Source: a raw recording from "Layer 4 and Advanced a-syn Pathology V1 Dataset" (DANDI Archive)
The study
Alpha-synuclein preformed fibrils, which seed Lewy-like aggregates, were injected into mouse primary visual cortex (V1), and neuronal calcium was imaged there in vivo, in layer 4 at 3-6 months and at an advanced stage 11-13 months after injection. The file does not say whether this mouse got fibrils or was a control.

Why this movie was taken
It is one of many recordings, not chosen for what it shows. A live Thy1-jRGECO1a mouse was imaged in V1, 11 months after injection, in a run labelled DG (read as drifting gratings; stimulus times not stored). jRGECO1a is a red calcium indicator in excitatory neurons; it brightens when they fire and does not label aggregates. Left: fluorescence. Right: the same field as rise above each pixel's 30th percentile in the clip, 0% (black) to +72% (white); fine speckle is noise, embossed edges are tissue motion. Raw frames 397-996 of 1500 at 10 Hz, 4 averaged per frame: 150 frames, 0-59.6 s from clip start. Frames were rigidly aligned and smoothed in time and space, so brief events are blurred. Scale not recorded; the view may be rotated or mirrored.

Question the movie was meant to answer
Which structures in this field change in brightness during the visual stimulation run, when, and do any change together?

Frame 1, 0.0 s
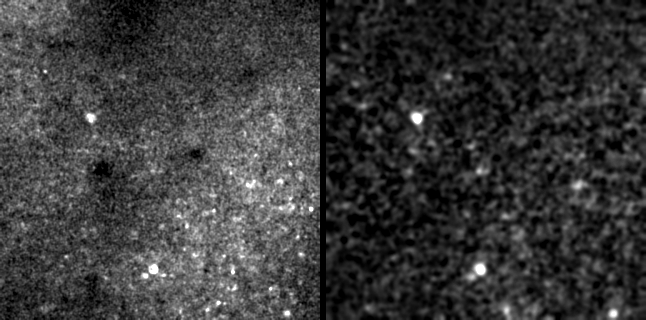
This is a patch of primary visual cortex in a living mouse, where excitatory neurons sit in a dense felt of dendrites and axons, the neuropil. When one of these neurons spikes, voltage-gated channels admit calcium, which binds jRGECO1a and raises its fluorescence; pumps and buffers then clear the calcium over hundreds of milliseconds or more. In healthy V1, drifting gratings drive cells selectively by orientation and direction, so firing is usually sparse. The run asks which cells respond and whether any respond together. Stimulus times and fibril status are unknown, so neither tuning nor pathology can be read directly.

The clip opens mid-run with a handful of cells already active. Three compact, soma-like structures stand far above their own baselines: one in dimmer tissue, one ringed, as expected when indicator fills cytoplasm but spares the nucleus, and one at the field's edge. A few weaker spots are also up. The diffuse tissue between the cells is raised too, about 10% above its own baseline, so the neuropil may be active along with them; the heavier speckle on top is noise. Many small bright puncta in the brighter tissue barely register as change; they are probably indicator trapped in lysosomes, known for jRGECO1a in mouse V1 [PMC4846379], or age-related lipofuscin. Dark gaps are probably blood vessels. Simultaneous elevation in one frame does not yet establish coordinated firing.

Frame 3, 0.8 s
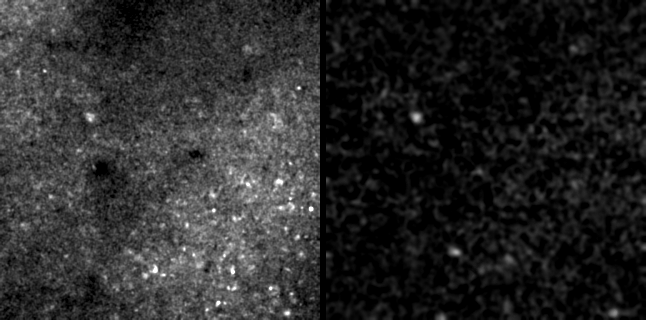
The two strongly active neurons are now clearing calcium, but at different rates. The ringed cell falls from far above baseline to almost none of its excess in under a second, while the cell in dimmer tissue declines more slowly and is still raised. Bright puncta beside the ringed cell persist, so a focus shift is an unlikely cause of its loss. Its spiking has probably stopped or slowed sharply, leaving pumps and buffers to win; the other cell may still be firing a little, or may have started with a larger calcium load. The edge cell and most of the weaker spots also fade.

Against this decline, a small structure close to the ringed cell, quiet at first, rises steadily as that cell falls, and a weaker spot appears at the lower edge. Some activity is therefore passing to other cells, although one such handover could be chance. The diffuse tissue signal meanwhile drops with the main cells, from about 10% above baseline to under 3%. Part of the loss of speckle is only noise, but the fall itself is real and fits shared neuropil calcium subsiding as the active cells stop.

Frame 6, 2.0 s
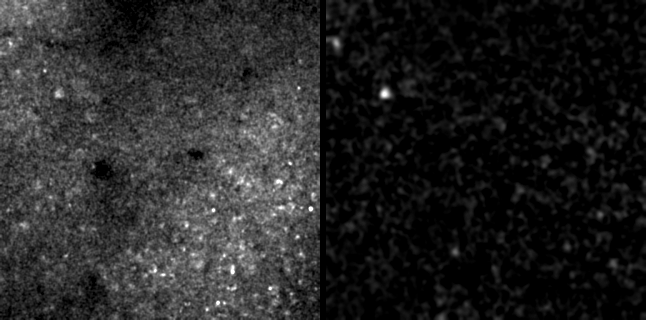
A new neuron has begun firing beside the slowly declining cell in the dimmer tissue, so activity has again shifted between neurons rather than involved the whole field. This round soma, quiet at 0.8 s, is clearly raised by 1.2 s, near its peak by 1.6 s and still high at 2.0 s. A rise this fast and a hold this long suggest a burst or continued spiking, although slow indicator decay and the smoothing also prolong it.

A smaller structure at the nearby field margin rises over the same frames and also stays up. The pair could share visual drive or local input, but one shared episode cannot separate that from coincidence.

The older neuron beside the new soma loses nearly all its excess by 1.6 s, so any remaining firing has probably stopped. The small structure near the ringed cell, still strong at 1.2 s, then fades more gradually to a weak remnant. The neuropil shows no clear shared rise.

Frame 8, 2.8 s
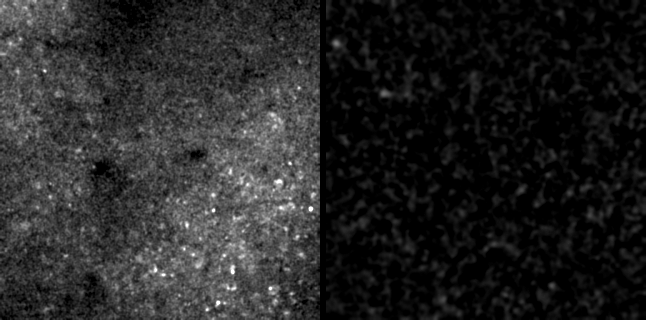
The paired cells are now clearing their calcium, and for the first time no other neuron clearly takes over, leaving this the quietest moment of the clip so far. The round soma in the dimmer tissue falls steadily from its strong signal at 2.0 s through 2.4 s to a weak remnant at 2.8 s. Its spiking has therefore probably stopped or become sparse, because a decline over several hundred milliseconds is about what calcium extrusion and jRGECO1a unbinding would give.

The smaller structure at the margin fades over the same frames but keeps more of its lower peak, so the two end at similar levels. Having risen together, they now also fall together, which fits a shared input ending. But indicator kinetics alone would make two decays look alike, so the link remains tentative.

The remnant near the ringed cell is lost by 2.4 s, and the neuropil shows no coherent change.

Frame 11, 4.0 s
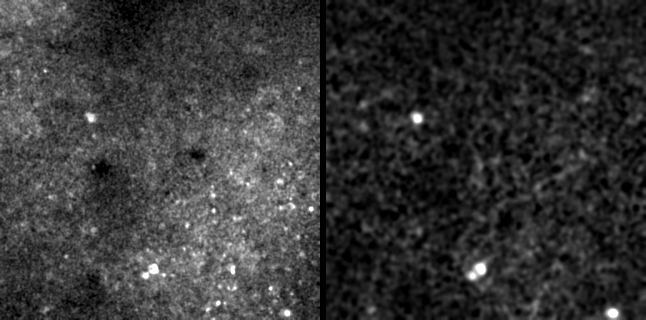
The lull ends as several separated excitatory neurons become active within about a second, the closest to group activation so far. Two cells lead: a cell near the lower corner and another at the lower edge on the dimmer side are about equally raised at 3.2 s. The corner cell goes on to a strong response by 3.6 s, while the lower-edge cell peaks lower and is already declining by 4.0 s, so the responses differ. At 3.6 s a soma in the dimmer tissue, not far from a dark gap, and a larger ringed structure in the puncta-rich tissue have begun to rise; both are strong at 4.0 s. A smaller body touching the latter follows, faint at 3.6 s and bright at 4.0 s; it may be a neighbouring cell or part of the same neuron.

The diffuse tissue signal rises with the first cells and is about 9% above baseline by 4.0 s, with faint thread-like elements in it, probably calcium in dendrites or axons, though residual motion could contribute to the threads. A common visual input or local recurrent excitation could recruit these cells, but staggered onsets, blurred by smoothing, do not show who drives whom.

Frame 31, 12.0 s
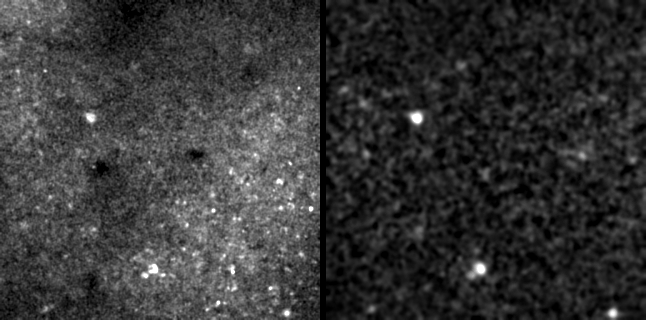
The same excitatory neurons are being recruited again, which strengthens the case for co-activation. The soma near the dark gap, the larger structure in the puncta-rich tissue and the corner cell are strong at 8.0 s, nearly silent by 9.6-10.4 s, and raised together again by 11.6-12.0 s. Activity at 4, 8 and 12 s suggests a rhythm of about 4 s, probably set by repeated gratings, though spontaneous network events could also recur. The trio occupies the same positions as the three cells active at 0.0 s, so the 4.0 s event was a return rather than a fresh group.

Membership and timing still differ. After the 4 s event the small body stays bright at 4.8 s, when its larger neighbour has already faded, and it responds more weakly at 12.0 s, so the two do not scale together. The round soma that fired near 2 s also comes back at 4.8 s with its margin partner much weaker, which weakens the idea of a shared input. A cell near the dimmer lower flank peaks at about 8.4 s and is fading when a second cell just beside it peaks at 9.6 s, a handover between neighbours. A right-edge cell fires in both troughs, at 6.8 and 10.4-10.8 s, just before the next group response, so it follows a different phase.

The diffuse background dips and recovers with the group, reaching about 15% above baseline at 7.6 s, possibly as shared neuropil calcium, although residual motion or blood-flow changes could contribute.

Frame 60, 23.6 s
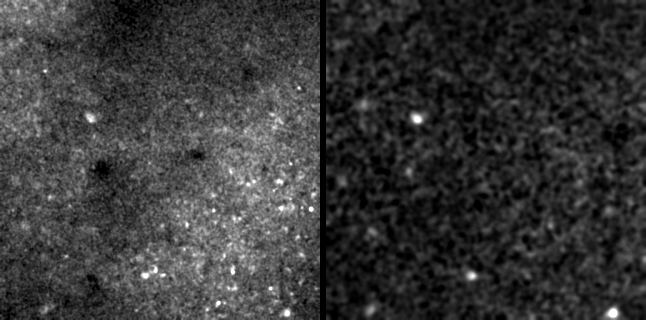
The cortex is still switching between recruitment and quiet at roughly the same pace, but the group is not fixed. Near 16 s the soma near the dark gap, the larger structure and the corner cell respond only partly, while the dimmer flank cell is strong. The trio is then strong together at 19.6-20.0 s, nearly silent by 21.2 s, and only the soma and corner cell return strongly by 23.6 s. That timing fits the 4 s rhythm and probably repeated visual drive.

The soma and corner cell are not tied to that beat. Both brighten in the trough at 21.6-22.0 s, with the small body weakly up, while the larger structure stays at baseline; they dip and then rise again on the beat. Two other cells in the brighter tissue also rise weakly at 21.6-22.4 s, and the margin cell seen near 2 s fires without its former partner at 16.8-17.6 s. Something other than the main rhythm, perhaps spontaneous firing or another stimulus phase, must drive these cells too.

At 23.6 s the small body brightens while its neighbour stays near baseline, reversing their balance at 12.0 s. This favours two separate neurons, perhaps preferring different gratings, over one neuron with two parts.

The diffuse background is high at 19.6-20.0 s, low through the trough, including the 22 s event, and high again by 23.6 s. The dark gaps rise only about half as much as the brighter tissue, and the puncta keep a nearly constant excess over their surroundings. That fits neuropil calcium better than stray stimulus light or focus drift alone.

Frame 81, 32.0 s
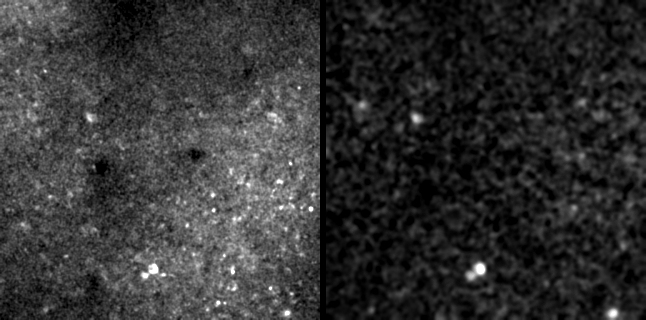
The cortical group misses a beat and is then recruited again near the next point of the 4 s rhythm. The soma near the dark gap, the corner cell and the small body are still strong at 24.0-24.4 s, with the larger structure silent, and as they fade the margin cell fires strongly on its own at 25.2 s. Near 28.0 s, when the rhythm predicts activity, the soma, the larger structure and the corner cell never leave baseline, so their response is absent rather than early. The beat is not lost: the lower-edge cell responds clearly at 27.6 s and the diffuse background rises about 6%, roughly half its usual amount. A non-preferred grating for the trio is one explanation. The background therefore follows the beat more faithfully than these somata do, as neuropil often does during gratings in other V1 recordings [PMC5519560].

Recruitment returns by 31.2 s. The larger structure is already strong, with the soma and corner cell rising behind it; both are strong at 31.6 s and then decline. At 4.0 s the corner cell was among the leaders, so onset order is not fixed, arguing against one consistent driver.

The larger structure again outshines its small neighbour, supporting two neurons. A dimmer-tissue cell, weakly raised at 29.6-30.4 s, fades by 31.2 s, so some activity still falls in the trough.

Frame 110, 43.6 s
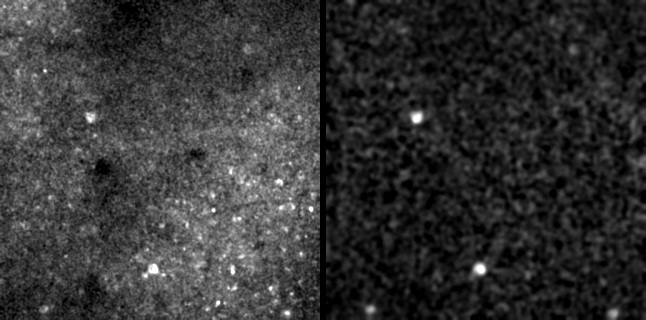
Three successive recruitments draw on overlapping but different sets of excitatory neurons, consistent with V1 cells responding selectively to changing gratings. At 35.2-36.0 s the corner cell and the lower-edge cell carry the beat, with the small neighbour and a mid-field spot weaker, while the soma near the dark gap and the larger structure hardly respond. At 39.6-40.0 s the larger structure, its small neighbour and the corner cell are strong, while the soma near the dark gap is only weakly raised and a spot beside it is at least as bright. By 43.6 s the soma and larger structure are strong, having risen together from 43.2 s, but the corner cell is weak and the small neighbour near baseline. That neighbour's absence again favours two neurons. The lower-edge cell responds on all three beats.

Between beats other cells take turns: a spot in the puncta-rich tissue at 32.8 s, the round dimmer-tissue soma at 36.8 s and the right-edge cell at 38.0-38.8 s, again just before a group response. The larger structure keeps only a remnant at 40.8 s, and a weak cell at the dimmer margin lasts to 41.6 s.

A beaded, thread-like element in the brighter tissue keeps its position through 39.6-40.0 s, so it is probably a dendrite or axon carrying calcium. It is not evident at 43.6 s despite a moderate, fairly even background rise, so general brightening alone does not explain it.

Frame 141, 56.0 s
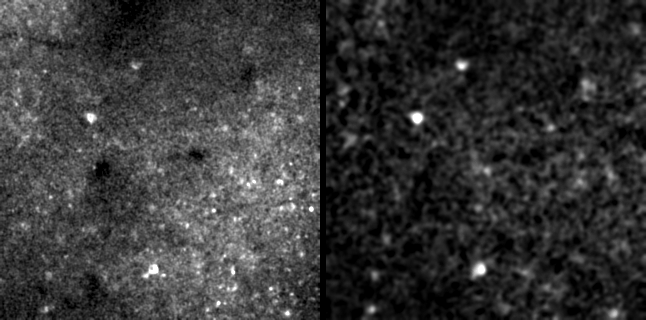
The cortex now enters its busiest stretch, with a strong event between two beats, and then reaches active phases near 52 and 56 s that match the 4 s rhythm. The 48 s beat is carried mainly by the lower-edge cell and then the larger structure, followed at 49.2 s by a cell in the puncta-rich tissue. At 49.6-50.4 s, midway between beats, the larger structure flashes again with its small neighbour, the corner cell, a dimmer flank cell and a cell in the brighter tissue, and the diffuse background rises about 12%, as much as on a strong beat. An arousal change or spontaneous network event could do this, as could a change in the stimulus.

The soma near the dark gap sits out that event. It is strong at 52.0-52.8 s, dims but stays clearly raised at 54.4 s, and is strong again by 55.6-56.0 s. The corner cell, strong from 50.0 to 52.0 s, clears within a second and returns only weakly.

The small neighbour stays raised from 50.0 to about 55 s while the larger structure rises and falls, near baseline at 52.8-54.0 s and taking over by 55.6 s. This opposed timing is the best evidence yet for two neurons, perhaps driven by different gratings or phases. A cell at the dimmer tissue's flank also holds from 52.0 to 54.4 s, longer than indicator decay readily explains, so it probably keeps spiking. It fades as another dimmer-tissue soma rises from about 55 s.

The diffuse background sinks while these trough cells persist, so it does not track every neuron's firing.

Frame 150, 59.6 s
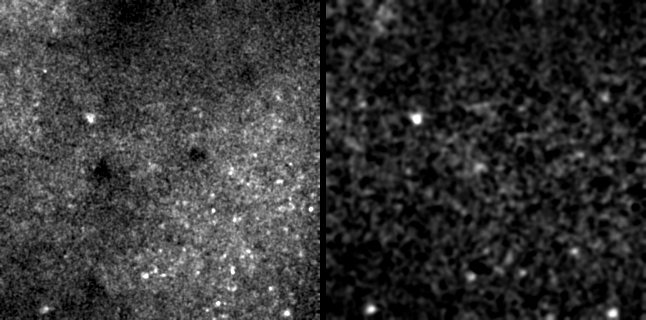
The cortex completes one more cycle, and the clip ends on the next active phase, near 60 s as the 4 s rhythm predicts. The larger structure loses its excess by 56.8 s, whereas the soma near the dark gap and the dimmer-tissue soma decline over more than a second. The faster loss probably reflects spiking that ended earlier, or a smaller calcium load.

Other neurons again fill the trough: a spot in mid-field stays raised from 56.8 to 57.6 s, and a cell at the dimmer margin rises by 57.6 s. Both fade by 58.4 s, when the small neighbour, the corner cell and cells near the opposite edge come up together.

The corner cell therefore starts about a second before the soma, which only rises from 59.2 s; both are strong at 59.6 s, joined by the lower-edge cell, which climbs from 58.8 s. The larger structure stays near baseline while its small neighbour remains up, so the rhythm persists while membership changes, consistent with selective responses to different gratings. The background also starts rising near 58 s, before the soma, which fits input reaching the neuropil ahead of that cell's own firing.

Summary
Excitatory neurons in this patch of V1 admit calcium when they spike, which brightens jRGECO1a. Pumps and buffers then clear it, so most cells show brief rises that decay over about a second, part of which is smoothing. The main trio, a soma near the dark gap, a larger ringed cell in puncta-rich tissue and a corner cell, is active at 0.0 s in the positions where it later recurs, together with a raised background. Other neurons fired at 1.2-2.0 s, and the field was quiet at 2.8 s.

Recruitment then came about every 4 s to the end of the clip, with changing membership. A lower-edge cell responds on every beat from 4 to 60 s, including near 28 s, when the whole trio is silent, and 36 s, when only the corner cell of the trio is strong. The ringed cell responds weakly near 16 s and hardly at all near 24, 28, 36 and 60 s, so cells skip cycles without losing the beat. Some activity is off the beat: the soma and corner cell at 22 s, and a large event at 50 s. Repeated gratings probably set the rhythm: other recordings from this mouse and from three others also brighten on a 4.0 s cycle. Selectivity may explain the skips.

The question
Largely answered for which structures change and when. The soma near the dark gap, the ringed cell and the corner cell change most, and often together (0.0, 4.0, 8.0, 12.0 and 19.6-20.0 s); the lower-edge cell is the most regular. The link is loose: the corner cell is weak at 43.6 s, and the ringed cell is near baseline at 59.6 s while the soma, corner cell and lower-edge cell are strong. The ringed cell's small neighbour often follows a different course (23.6, 52.4-54.4 s). A right-edge cell fires in several troughs just before the group (6.8, 10.4-10.8, 38.4 s). The round soma and margin structure that rose together near 2 s later fire apart, so that pairing was probably chance. Most bright puncta change little. Without stimulus times, off-beat events cannot be assigned to stimulus or spontaneous activity, and neither tuning nor an effect of fibrils can be judged.

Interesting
1. The ringed cell's small neighbour stays raised from about 50 to 55 s, far longer than its other responses, while the ringed cell flashes on and off. The hold starts in the off-beat event near 50 s, when several cells and the background rise together. This could mean sustained spiking, an arousal change or impaired calcium clearance; the neighbour clears within about a second or two elsewhere, which argues against a fixed clearance fault. I am fairly sure of the hold, since it persists when the ringed cell is at baseline, and unsure of the cause. Test with running and pupil records, simultaneous electrical recording, and fibril versus control mice.

2. Diffuse background rises about 5-15% on every beat, even when the trio is silent (28.0 s). It is stronger in bright tissue than in dark gaps, and it leaves the puncta's excess over their surroundings almost unchanged, so a brightness or focus change is unlikely and a uniform light leak can be only part of it. Neuropil calcium carrying broader input than these somata is the best reading, as neuropil responds to gratings more reliably than somata in other V1 recordings [PMC5519560]. Confidence is moderate. Run with the screen shielded, and with the stimulus off.

3. Many puncta stay bright while nearby neurons cycle. Indicator trapped in lysosomes, reported in this kind of Thy1 mouse [PMC6181368], or age-related lipofuscin is likely, with moderate confidence; the indicator does not report aggregates. Test with spectral imaging, an indicator-free littermate, and LAMP1 and phospho-synuclein staining.

